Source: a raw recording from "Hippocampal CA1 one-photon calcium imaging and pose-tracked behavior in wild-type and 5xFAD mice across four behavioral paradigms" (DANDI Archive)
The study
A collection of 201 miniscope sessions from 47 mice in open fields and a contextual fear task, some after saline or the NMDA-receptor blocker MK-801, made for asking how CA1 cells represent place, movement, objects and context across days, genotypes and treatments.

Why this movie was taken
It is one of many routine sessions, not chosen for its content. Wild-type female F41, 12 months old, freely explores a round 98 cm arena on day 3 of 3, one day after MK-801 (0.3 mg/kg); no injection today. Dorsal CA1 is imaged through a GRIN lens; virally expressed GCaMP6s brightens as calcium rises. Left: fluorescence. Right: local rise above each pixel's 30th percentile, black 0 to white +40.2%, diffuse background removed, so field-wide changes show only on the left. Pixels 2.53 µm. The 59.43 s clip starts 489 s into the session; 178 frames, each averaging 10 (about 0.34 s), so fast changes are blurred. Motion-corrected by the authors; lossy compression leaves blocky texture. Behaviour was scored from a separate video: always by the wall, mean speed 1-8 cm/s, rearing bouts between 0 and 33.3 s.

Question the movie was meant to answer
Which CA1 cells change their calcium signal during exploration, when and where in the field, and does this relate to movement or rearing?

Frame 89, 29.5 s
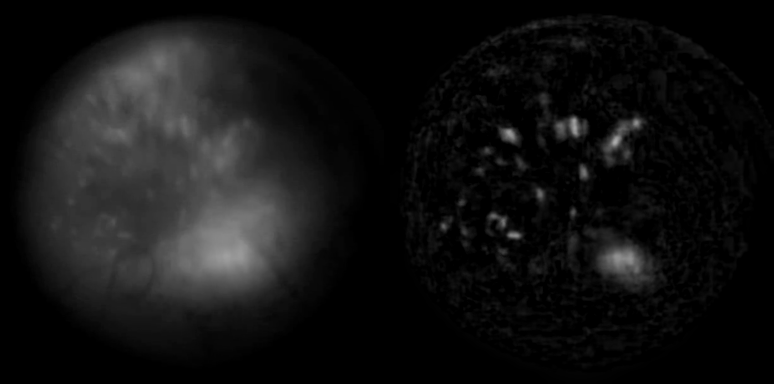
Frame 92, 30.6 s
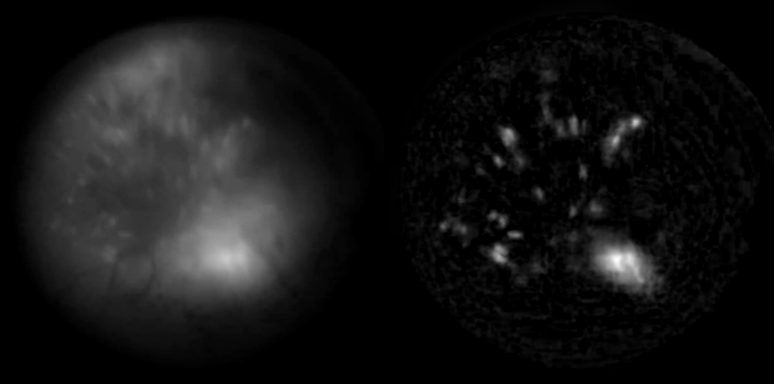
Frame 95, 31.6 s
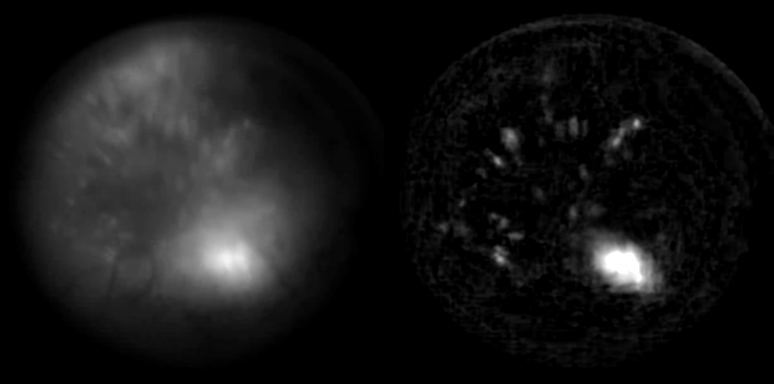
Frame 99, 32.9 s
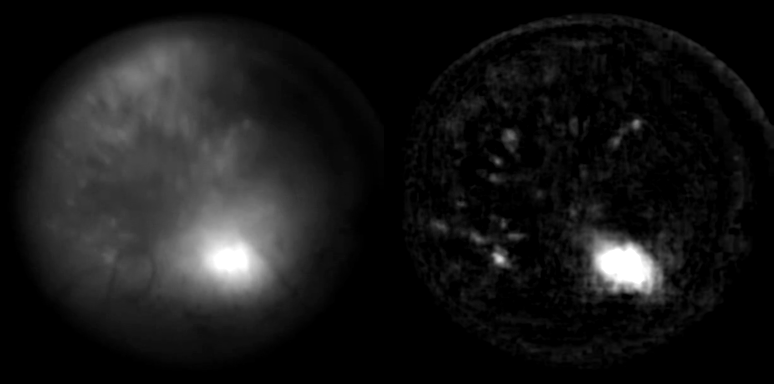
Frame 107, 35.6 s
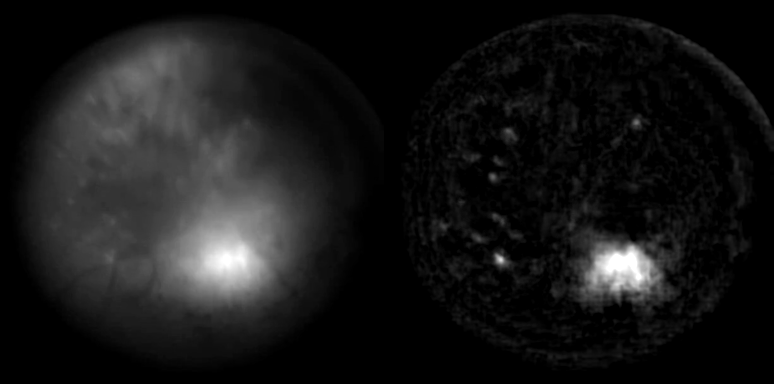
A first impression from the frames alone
A slow, confined CA1 calcium event rises for about five seconds and its peak moves to one flank. The frames show a source much wider than a soma that climbs from 28.5 s to 33.2-33.6 s, then dims at its core while its lower-left flank gains signal until about 39 s. It fades by about 51.7 s without returning. The raw fluorescence shows the same course. An ordinary somatic burst would dim in place. Published aberrant calcium microwaves after viral indicator expression resemble it in speed and plateau, as cited in the notes. Sequential firing of deeper cells, or astrocyte calcium if the promoter labels astrocytes, remains possible. If such events are common, they would contaminate place and activity measures in this dataset.

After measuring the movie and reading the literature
Slow spreading calcium patches in two wild-type mice
In 2 of 6 one-minute hippocampal clips, from two wild-type mice, a patch of tissue roughly 150 µm across slowly lit up and the glow then spread sideways over several seconds, which resembles a published side effect of virus-delivered calcium sensors, although the cells and the cause were not tested.

The cause was not testable here: there is no histology, expression time, electrical recording or full-rate data. What is seen is the following.

In mouse F41 a blurred patch of CA1 brightens from about 28.3 s, reaches at least 2.5 times rest at 33-34 s and fades by about 51 s. It measures 103 µm early and 178 µm later, enlarged by scatter. While core, north and east dim from 33.6 s, the lower-left flank keeps rising to 38-39 s. One fixed footprint added to quiet frames peaks at a single time everywhere, so a stationary glow does not explain it. The brightest raw pixel stays put; the local peak time and the centroid move.

Of 5 other clips, 1 repeats it. F37, wild type and given saline, shows a second patch igniting at 18 s whose lower edge gains while its upper edge loses. Half-rise runs from 19.1 to 22.8 s along it, against a constant 19.1 s for a static source, at roughly 22-27 µm/s. F37 also starts with a large patch already decaying, which cannot be tested for spread. F41 a month earlier, F31, F36 and F08 show nothing of this size, each for one minute only. That is 2 of 6 clips and 2 of 5 mice. The saline case shows MK-801 is not required; it does not show it is irrelevant in F41.

The nearest opened paper describes aberrant calcium microwaves after AAV-synapsin indicators: CA1, confined, 5-25 µm/s, plateau-like. This dataset used AAV-DJ-CAG-GCaMP6s near 1e13 vg/ml. What is left as new is the CAG promoter, one-photon miniscope and free movement. The fit is imperfect: patches are smaller than the published 200-300 µm, and some speed estimates (35 µm/s in F37, 47 µm/s in F41) exceed the range.

Rivals remain. Astrocytes may be labelled. Two out-of-focus groups handing over fit F41 with R2 0.994, and its half-rise stops advancing beyond 56 px, so a continuous front is not proved. Slowness is weak evidence, since ordinary sources last about 5 s, and peak-time spread alone is not specific. No link to rearing or to suppression of other cells could be shown.

Ten-frame averaging cannot create a 5 s lag and the left panel is not background-subtracted; compression and the authors' motion correction were not checked against raw data. The excerpt limits any rate estimate. A full-session survey with expression time and histology would decide.

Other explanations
1. Astrocyte calcium wave, about 0.18. CAG is a general promoter, and multi-second rises at tens of µm/s are typical (established knowledge). The compact bodies in F37's first patch (25 local maxima in and around it) look like other labelled cells, but identity was not tested and that patch is not the spreading event.
2. Two or more out-of-focus neuronal groups firing in sequence, about 0.15. Two components explain 99.4% of F41, and many ordinary sources are slow. Against: amplitude and size exceed every ordinary source measured (broad score 1.07 and 0.97 against at most 0.54 elsewhere), and F37 half-rise is graded. Scatter between two groups could also grade it; not excluded.
3. Focal epileptiform event or spreading depolarisation, about 0.04. Confined, no field-wide invasion; no electrical recording to test it.
4. Processing, motion, focus or display artefact, about 0.03. Averaging 10 frames blurs 0.34 s and cannot make a 5 s lag; the left panel has no background subtraction; flanks are unclipped; static nulls fail in both mice. Lossy compression and the authors' motion correction were not tested against raw data. The 60 s excerpt hides recurrence and the onset of F37's first patch.

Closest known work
PMC11265795 (opened) is the nearest: aberrant hippocampal Ca2+ microwaves after AAV-synapsin GCaMP/R-CaMP. Same: CA1, wild-type mice included, GCaMP6s, titre about 1e13, confined, slow, plateau-like. Different: two-photon, cell-resolved, synapsin promoter; here a CAG promoter, one-photon miniscope through a GRIN lens, free movement, 12-13-month mice, smaller patches. It states that other promoters cannot be ruled out. Left as new: a candidate CAG case in a public miniscope dataset, 2 of 5 mice.
PMC8775446 (opened at passages): same construct, miniscope CA1; no such event in those passages.
PMC4770289 (abstract only): kainate-evoked large-scale CA1 epileptiform activity in freely moving mice.
PMC5784157 (abstract only): slow moving source in epileptic hippocampus in vitro.
PMC10998915 (abstract only): GCaMP6s in dentate gyrus and seizures.

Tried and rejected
Fixed source plus scatter: rejected by static nulls in F41 and F37. Motion or defocus: upper field stable, local vessel shifts only partly explained. Clipping: flanks unclipped. Suppression of other cells: active pixels fall steadily from 1463 (0-5 s) to 277 (37-42 s) and are 249 at 52-56 s, so not event-linked. MK-801 as a necessary cause: the saline mouse shows the event; a contribution in F41 is untested. Rearing as trigger: bouts at 31.1-33.3 s start after onset and earlier bouts had no event; one event cannot test a link. Broad detector: its area measure fires in most movies on ordinary activity or edges. Size-matched rescan: F31 reaches 0.54 at the lower-left tip of its strip, a cell-sized source (frames 105-130) and then an edge brightening as the field brightens, not a spreading patch; F36 0.30 and F08 0.29 are resolved cells. My first count of 'about ten' bodies in F37's first patch was by eye; local maxima give 25 in a larger box, so no exact number is claimed. Its parts fell to half at 2.4-6.4 s, but clipped start frames prevent reading a direction. NMF was not run on F37's second event alone.

